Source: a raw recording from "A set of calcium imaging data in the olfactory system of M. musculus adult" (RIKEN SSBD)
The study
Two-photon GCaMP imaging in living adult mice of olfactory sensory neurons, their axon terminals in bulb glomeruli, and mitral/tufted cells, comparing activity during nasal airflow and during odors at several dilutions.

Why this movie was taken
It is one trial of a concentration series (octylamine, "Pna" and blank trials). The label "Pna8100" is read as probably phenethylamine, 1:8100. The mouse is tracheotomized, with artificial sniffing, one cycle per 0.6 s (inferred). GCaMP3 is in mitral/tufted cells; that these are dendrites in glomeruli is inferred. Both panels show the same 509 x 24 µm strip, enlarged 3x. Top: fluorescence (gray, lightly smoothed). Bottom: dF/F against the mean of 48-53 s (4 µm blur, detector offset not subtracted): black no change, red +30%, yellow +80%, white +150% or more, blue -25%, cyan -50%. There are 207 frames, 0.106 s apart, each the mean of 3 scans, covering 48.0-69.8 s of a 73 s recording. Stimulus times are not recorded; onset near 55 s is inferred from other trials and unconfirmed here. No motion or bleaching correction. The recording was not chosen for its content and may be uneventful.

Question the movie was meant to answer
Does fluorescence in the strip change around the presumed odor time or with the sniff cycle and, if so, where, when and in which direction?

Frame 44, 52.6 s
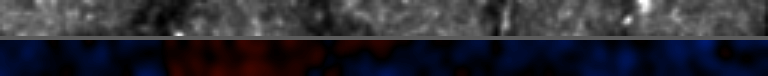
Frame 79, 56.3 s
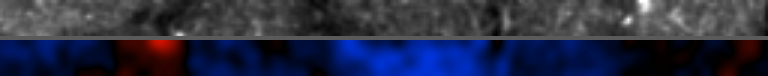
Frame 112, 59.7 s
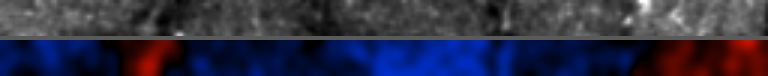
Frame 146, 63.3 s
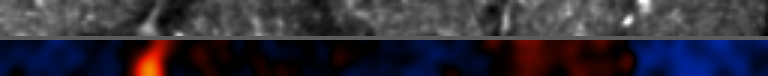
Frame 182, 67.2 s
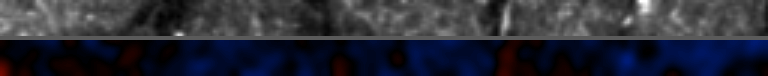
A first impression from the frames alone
Sustained low-calcium state below ordinary sniff troughs, which a blank trial partly shares. Seen: from about 55.0 s this group nearly misses a sniff peak, falls 12-18% below baseline with only a small sniff ripple, and regains sniff peaks abruptly near 61.8 s. The kymograph shows this as one block with sharp edges. Established: GCaMP3 decay fits the speed of the fall. Earlier notes: a blank trial shows a weaker drop (about 9%) in the same tufts. Inference: tonic as well as sniff-locked drive is withdrawn. Part of that comes from the delivery itself (airflow, pressure or a trace odor) and is perhaps deepened by odor. A glomerulus that reports flow by going quiet would affect how odor suppression is scored in this dataset.

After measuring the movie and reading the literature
A glomerulus goes quiet even in the blank
One patch of dendrites in the olfactory bulb of a single mouse, which normally brightens with every artificial sniff, dimmed at the presumed odor time in all five trials examined, most with strong octylamine and least, but clearly, in the one trial labeled as having no odor.

Not testable here: the cause. There is no flow or valve trace, no sensory-input imaging, no receptor block and only one blank. What follows is one strip in one mouse, with one trial per condition.

The dendritic field between the two dark gaps brightens with each artificial sniff. In the phenethylamine 1:8100 trial its last normal peak is at 54.77 s; it then sits near -15% until about 61.9 s. Troughs go from -7.3% to -16.8%, and every frame at 56-61 s is below the lowest earlier frame. The step is four times the largest drop in pre-onset windows, and in-plane motion is negligible. The observation is real. Its percentage depends on the display, because no detector offset was subtracted.

The field drops in 5 of 5 trials: blank -9.4%, octylamine 1:8100 -11.6%, phenethylamine -15.0%, octylamine 1:300 -20.6% and 1:100 -19.8%. Both weak odors are deeper than the blank, by 2.6 and 5.6 points. This fits odor suppression growing with dose and saturating, but three octylamine doses tested once, at a position 4.5-6 µm away from the blank, cannot prove it.

The first reader said the blank shares the drop: correct, 1 of 1. In that blank only 1 of 5 fields falls, so airflow did not simply fail. Either trace odor or a flow change specific to this field could be responsible. Trace odor is favored slightly because the octylamine-sensitive field next to it is transiently excited; flow is favored by the drop's square shape.

The reader also said that tonic drive is withdrawn. I cannot tell. Because GCaMP3 is slow compared with a 0.6 s sniff, losing the pulses alone can take the signal below ordinary troughs. Yet a pulse model allows a tonic share of zero to about 30% for decay times of 0.5 to 0.3 s, and misreports it when the decay time is wrong.

Lateral inhibition is open. In 4 of 5 trials an excited neighbor rises just before the drop; in phenethylamine it rises 0.7 s after. Specificity is limited too: in phenethylamine, 4 of 5 fields fall.

Odor suppression of mitral/tufted glomeruli is known and usually accompanies reduced glutamate input (PMC8059884); clean-air suppression of single cells is known too (PMC6597857). What remains is one blank with a sustained quiet state. The likely source paper could not be read and may plot it. The useful message is modest: for this field, weak-odor suppression should be scored against blanks, not only against the pre-odor baseline. Repeated blanks with a fresh line and recorded flow would decide.

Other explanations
1. Trace odor in the blank (about 50% for the blank part). For: R1, strongly octylamine-driven, is excited sniff by sniff in the blank (up to +16.5) and R2 gives one large cycle from 55.30 s. Against: R1 fades while C stays down.

2. Flow or pressure change at the valve (about 35%). For: the blank drop has sharp edges near 55.1-55.4 and 61.4 s and no decay. Against a global flow loss: only 1 of 5 fields measured falls in the blank (C); the other 4 do not, and L and ML keep full sniff amplitude (3.2 to 4.7 and 4.4 to 4.8). A field-specific flow effect is not excluded.

3. Lateral inhibition from excited neighbors (about 35% as a contributor to the mechanism; overlaps 1). For: in 4 of 5 trials field R2 rises about 0.1-0.2 s before C departs (blank 55.30/55.41; Oca8100 55.09/55.20; Oca300 54.88/55.09; Oca100 54.98/55.20), although C's departure can only be seen once a peak is missed. Against: in Pna C departs at 55.2 s and R2 rises from 55.94 s; in the blank C and R1 are not anticorrelated (r=+0.46); all a check.

4. Reduced sensory or glutamate input. Untested here; supported by PMC8059884 for other suppressed glomeruli.

5. Spontaneous fluctuation (<5%): 5 of 5 trials step beyond their own pre-onset null.

6. Motion, focus, bleaching, blood volume (<5%): see observation details; axial focus was not measured directly.

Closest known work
Nearest: PMC8059884 (opened, passages read). Same: odor suppression in mitral/tufted glomeruli, with suppressive calcium responses nearly always matched by suppressed glutamate input. Left as new: a sustained, partial drop of sniff-locked activity in a trial labeled blank, seen once.

PMC6597857 (opened, passages). Same: artificial inhalation, some cells suppressed by clean air, and incomplete odor clearance giving small transients. Differs: 0.25 Hz, single cells, suppression on each inhalation.

PMC11908152 (opened, passages). Same: mitral/tufted glomeruli over concentrations, more excitation with more suppression elsewhere. Differs: awake; no blank drop in passages read.

PMC13116878 (opened, passages). Same: basal glomerular activity partly depends on nasal airflow. Differs: slow baseline calcium, nostril plugging.

PMC3610170 (opened, passages). Mitral/tufted GCaMP2 imaging with sniffing; not described in passages read.

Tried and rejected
Corrected after rechecking: the earlier statement that tonic drive is at most about 16% did not hold; the model in a check leaves it undetermined. The earlier rejection of lateral inhibition rested on 1 of 5 trials and is withdrawn; 4 of 5 timings allow it. Shifts were first computed with a wrong pixel scale and are replaced by a check.

Rejected: in-plane motion; whole-strip dimming, since other fields rise; global sniff failure in the blank.

Against field-specificity: in Pna 4 of 5 fields fall (C -15.0, ML -6.0, R1 -5.7, L -3.2), and L and ML also lose ripple; the R1 step is barely outside its null.

Uninformative: exponential fits to Pna, Oca8100 and blank (tau 0.29, 0.15, 0.06; residual sniffs interrupt them). Octylamine values of R1/R2 above 30% use a guessed color scale clipped at 80%. A second blank was not in the list. Trial order is unknown.

Processing: display smoothing, three-scan averaging and the 48-53 s excerpt baseline cannot make a 6-s step, because full-cycle means were used and the step also appears against the preceding three cycles. The missing offset subtraction does change its percentage.

